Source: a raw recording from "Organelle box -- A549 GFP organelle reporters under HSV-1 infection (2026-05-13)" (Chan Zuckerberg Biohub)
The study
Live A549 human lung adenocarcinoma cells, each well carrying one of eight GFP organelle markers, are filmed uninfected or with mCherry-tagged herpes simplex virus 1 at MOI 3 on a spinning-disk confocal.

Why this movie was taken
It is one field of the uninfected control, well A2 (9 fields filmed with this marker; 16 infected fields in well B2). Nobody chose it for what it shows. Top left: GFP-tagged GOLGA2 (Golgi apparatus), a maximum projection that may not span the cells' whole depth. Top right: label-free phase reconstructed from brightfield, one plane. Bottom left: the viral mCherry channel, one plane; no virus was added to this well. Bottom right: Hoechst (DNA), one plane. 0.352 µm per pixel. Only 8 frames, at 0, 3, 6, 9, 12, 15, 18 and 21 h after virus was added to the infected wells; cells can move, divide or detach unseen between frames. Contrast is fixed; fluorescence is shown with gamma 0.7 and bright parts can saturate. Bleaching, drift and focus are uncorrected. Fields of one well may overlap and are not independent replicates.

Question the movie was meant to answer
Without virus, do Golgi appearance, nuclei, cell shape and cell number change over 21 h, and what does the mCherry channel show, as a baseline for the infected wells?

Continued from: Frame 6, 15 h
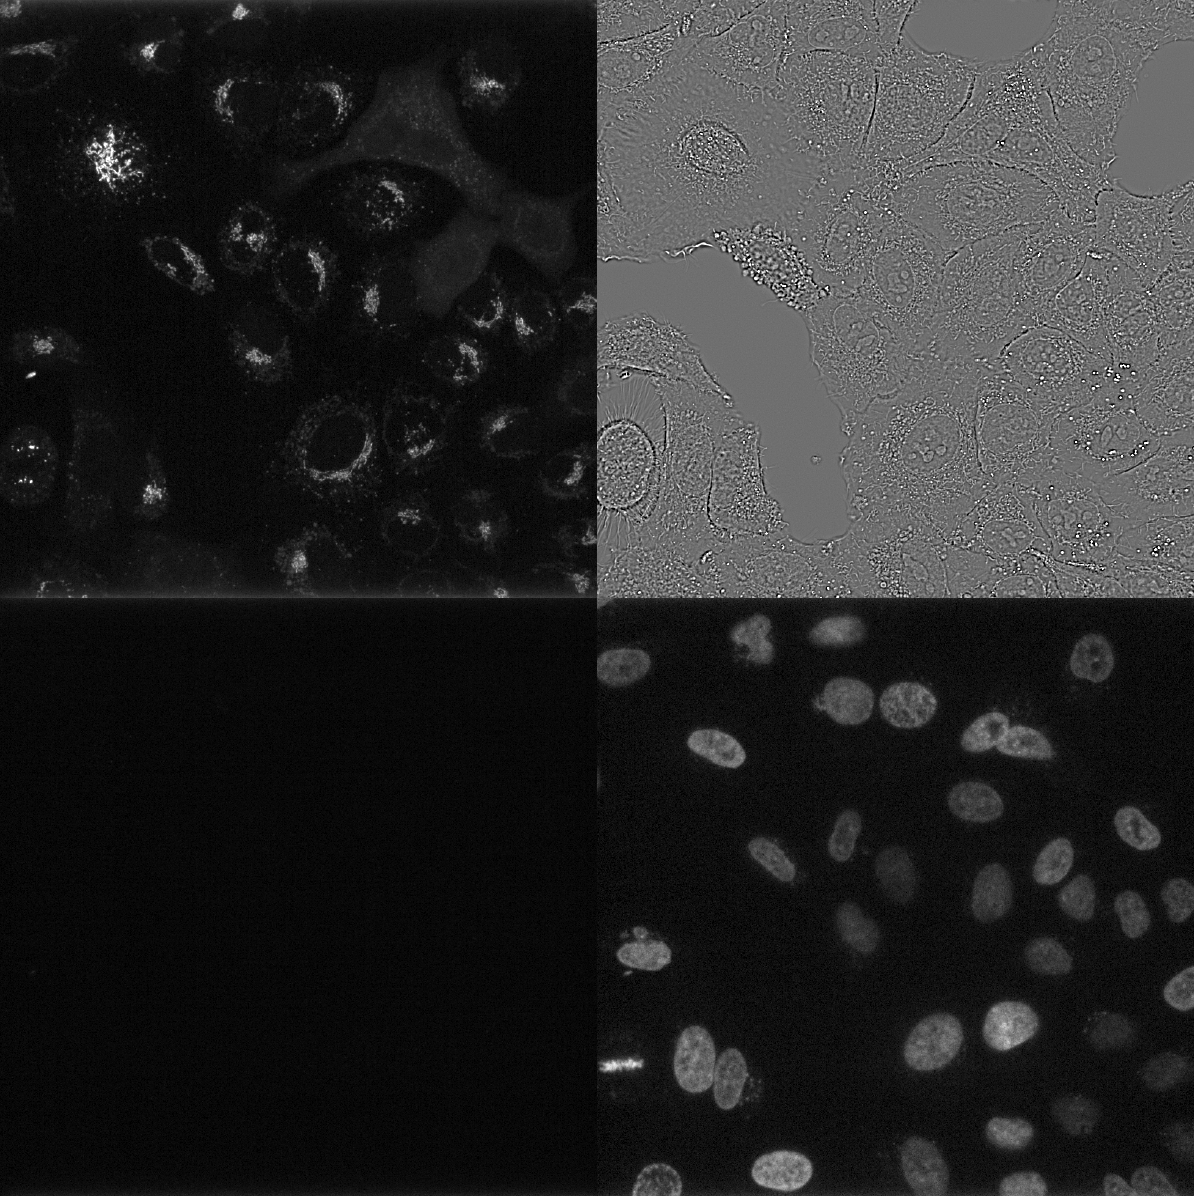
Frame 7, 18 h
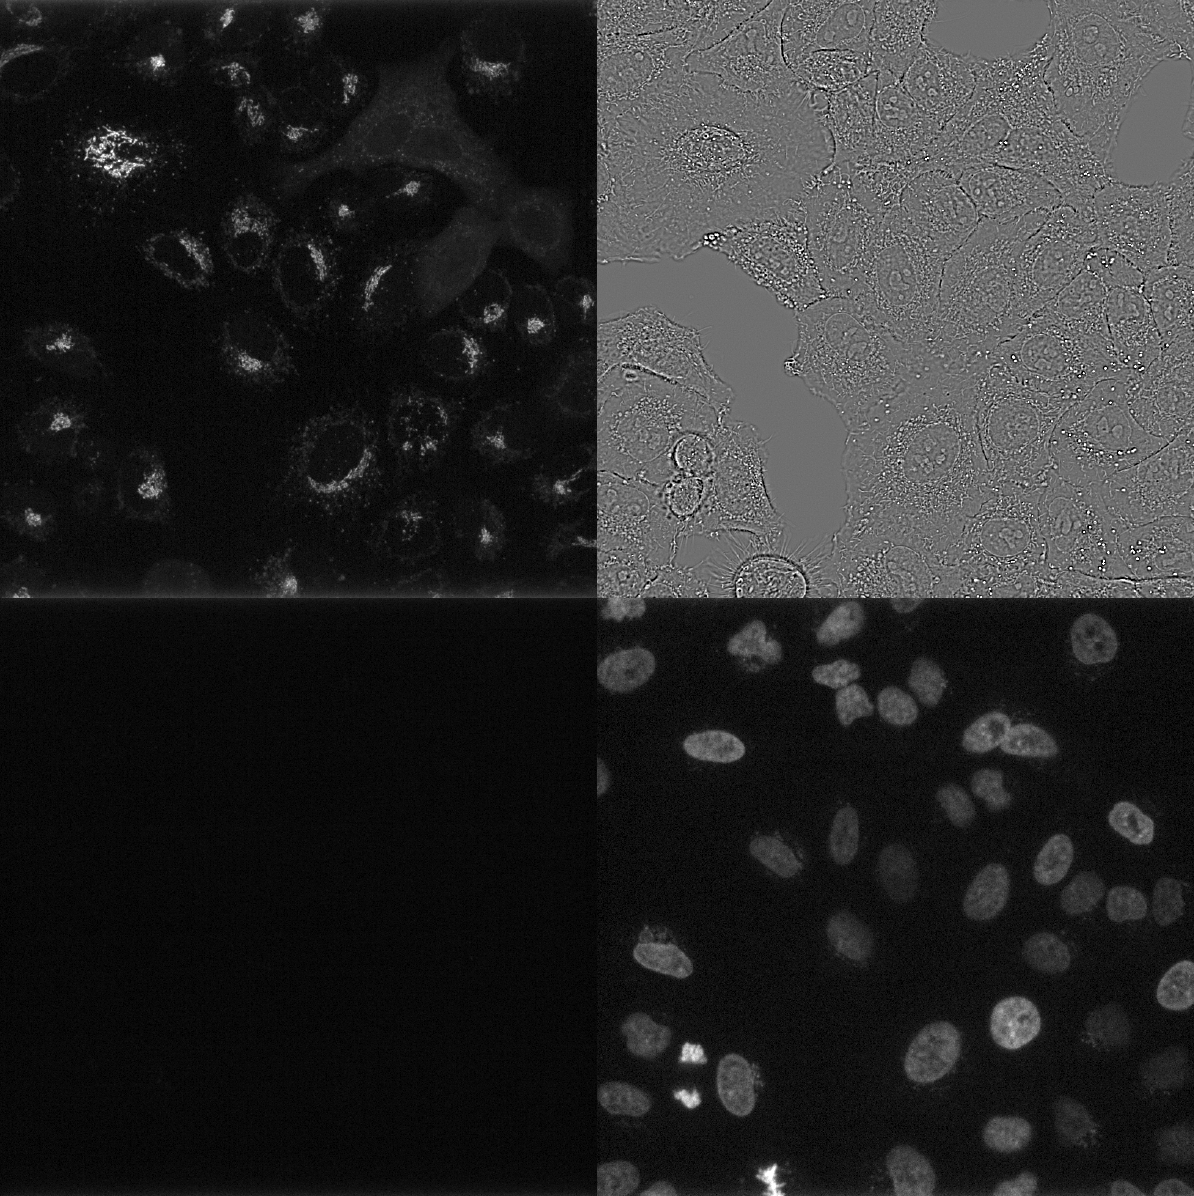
Division has become frequent, and each completed one again yields gathered Golgi. The left-edge metaphase cell now has two daughters with compact GOLGA2 clumps. The upper-centre pair has become four nuclei, each with its own Golgi, so both cells divided unseen; their crescent-shaped Golgi at 15 h may have been ribbons loosening in G2, a step other cells need before mitosis (PMC9263219). The central cell whose Golgi had scattered over an uncondensed nucleus has also given two daughters with compact Golgi, which fits pre-mitotic loosening, and the bottom-left prophase cell probably divided too.

Two cells are in mitosis. One, low on the left, is in late anaphase or telophase, its compact chromatin masses in paired rounded bodies; another at the bottom edge has rounded up with condensed chromosomes. Both had weak GFP beforehand, so their Golgi cannot be judged. A lower-right nucleus has rounded and coarsened as its Golgi splits into clumps, perhaps approaching mitosis.

The contracted cell has flattened again, so its contraction was reversible. The left-hand Hoechst-positive bodies now form a granular cap by the Golgi, favouring vesicles over micronuclei. mCherry shows no cell-shaped signal.

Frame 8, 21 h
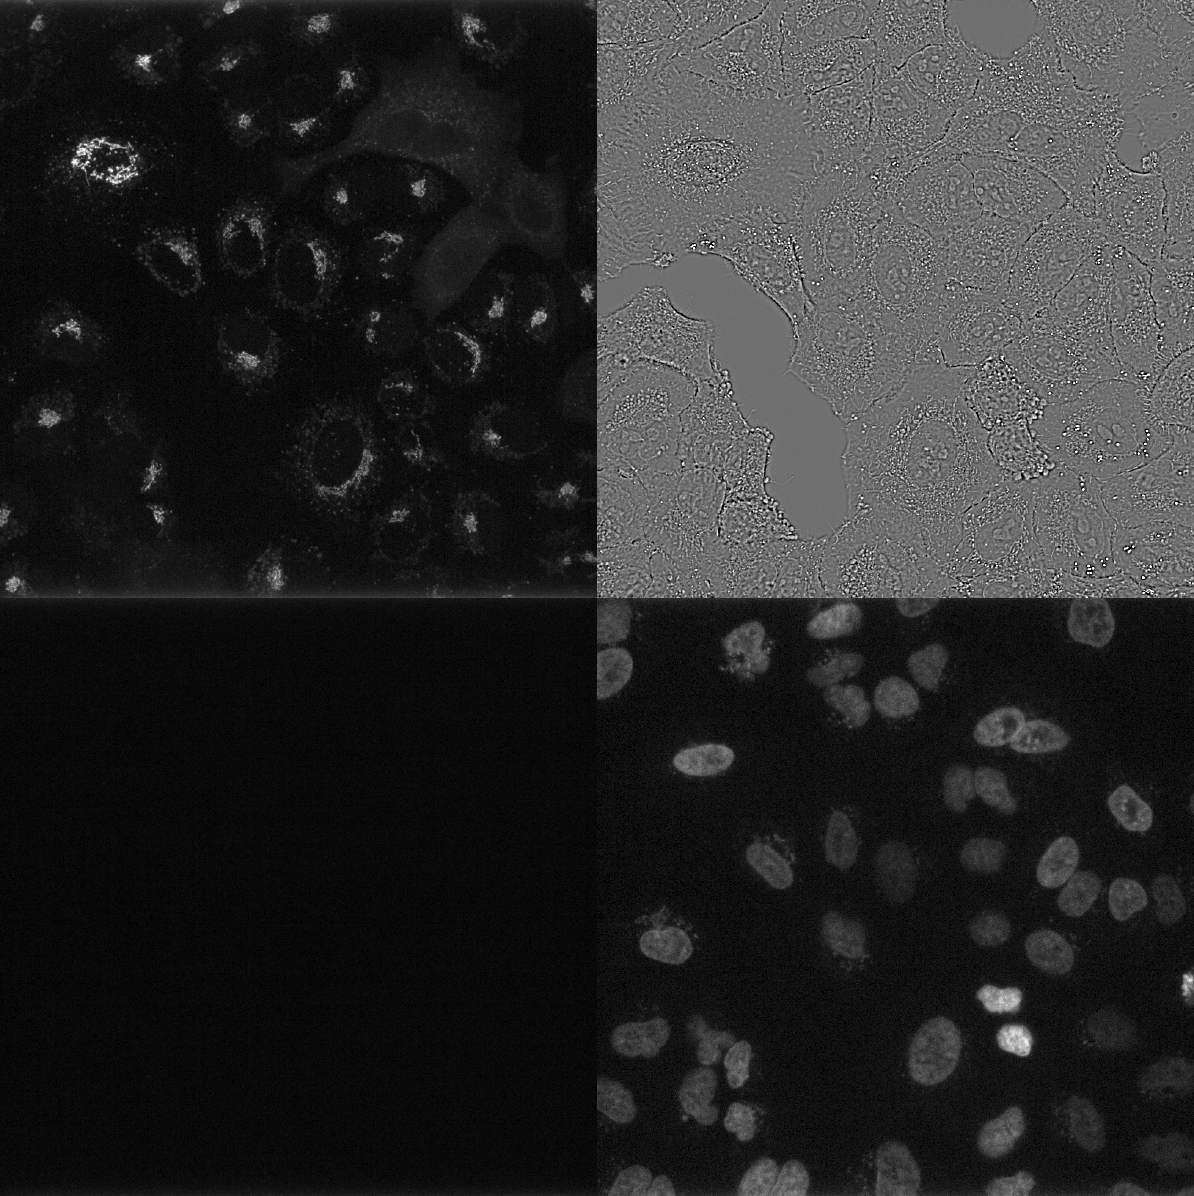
The sheet is still proliferating. The lower-right cell suspected of nearing mitosis has divided: its two compact, bright nuclei probably sit in telophase or early G1, and its granular daughters have not fully flattened. Their GOLGA2 forms loose strands and small clumps, suggesting ribbon assembly in progress. A centre-right cell and the low-left neighbour of the anaphase cell divided unseen, each leaving two nuclei with separate Golgi. Both mitotic cells from 18 h now have paired interphase nuclei, one markedly lobed, and a right-edge cell with diffuse GFP has rounded up and condensed its chromatin.

Spreading and division have nearly filled the upper right gap and narrowed the larger one, leaving about 6% of the field open against 27% at 0 h. The large flat cell's Golgi has reopened into a ring in interphase. More nuclei now have Hoechst-channel puncta beside them, mostly off the brightest Golgi, so dye or autofluorescence in lysosomes remains likelier than GFP bleed-through.

The virus-free baseline is thus rising cell number, Golgi breakup around mitosis followed by recovery, variable interphase ribbons, and no cell-shaped mCherry signal.

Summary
A549 cells keep GOLGA2-bearing cis-Golgi stacks gathered near the nucleus, take them apart for mitosis and rebuild them in each daughter. At 0 h a patchy sheet held mostly compact Golgi, and one cell had condensed chromosomes and a broken ribbon. By 3 h it had two daughters with compact Golgi; a cell near the top edge repeated this between 3 and 6 h. At 6 and 9 h no cell was visibly in mitosis. Divisions resumed by 12 h and continued to 21 h, with metaphase Golgi dispersed into faint puncta (12 h) or into clumps in two groups flanking the chromosome plate (15 h). Some new daughters had open, branched Golgi that consolidated within 3 h, so assembly probably takes hours in some cells. Interphase ribbons also changed between clumps, arcs and rings. Meanwhile the cells spread and divided into the gaps, and open substrate fell from 27% to 6% of the field. Two contracted, granular cells flattened again, one between 0 and 3 h and one contracted at 6 h and flat by 18 h, so contraction alone did not mean death.

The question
Partly answered. Without virus, Golgi shape varies between cells and over time, but widespread dispersal was seen only in mitotic cells or cells that had divided by the next frame, and recovered afterwards. Cells with diffuse GFP are a separate exception, present from 0 h. The brightest Golgi signal fell by about 30% over 21 h (display gamma undone), here and in a second uninfected field, while one diffuse-GFP cell did not dim, so bleaching alone is an unlikely cause. Nuclei stayed mostly smooth ovals, with condensed chromatin in mitosis, some lobed daughters and puncta beside more nuclei by 21 h. Typical nuclear Hoechst signal more than halved in both fields, so dimming is not a sign of infection. Cells remained flat apart from mitotic rounding and temporary contraction. Visible nuclei rose from about 35 to 50 (0 versus 21 h), including some movement across the edges; about 15 divisions could be followed. mCherry showed no cell-shaped signal: cells stayed within one grey level of open substrate, with occasional debris-like spots, whereas cells in one infected field were unmistakably bright by 9 h. One field at 3 h intervals cannot give division rates, Golgi recovery times or well-to-well variation.

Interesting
1. The upper-right cells with diffuse GFP kept that pattern for 21 h, and their four tracked nuclei showed no division. Two of these nuclei separated at 3 h and touched in every other frame, always inside one continuous GFP outline, so they are probably in one binucleate cell. Mislocalised reporter and slow cycling could be linked, but confidence is low because other weak- or diffuse-GFP cells divided or entered mitosis. Stain endogenous GM130, a second Golgi marker and cell borders, and measure EdU uptake.

2. The large flat cell and the central ring-Golgi cell did not visibly divide. The ring-Golgi cell's nucleus grew from about 240 to 350 µm² in the imaged plane, while the flat cell's stayed near 200 to 230 µm². Either may be polyploid, senescent or slow in G2, with ring Golgi reflecting cell spreading. Persistence is fairly certain, cause unknown. Measure DNA content, p21 and centrosome number, and image in three dimensions.

3. Hoechst-channel puncta became commoner near nuclei by 21 h, from about 19 to 53 here and 7 to 134 in a second uninfected field with the same detection. They rarely sit on bright Golgi, and the brightest Golgi is almost absent from that channel, so GFP bleed-through is unlikely to explain them. Dye or autofluorescence in lysosomes seems likelier than micronuclei, with moderate confidence. Test with LysoTracker, LAMP1 and cells lacking Hoechst.

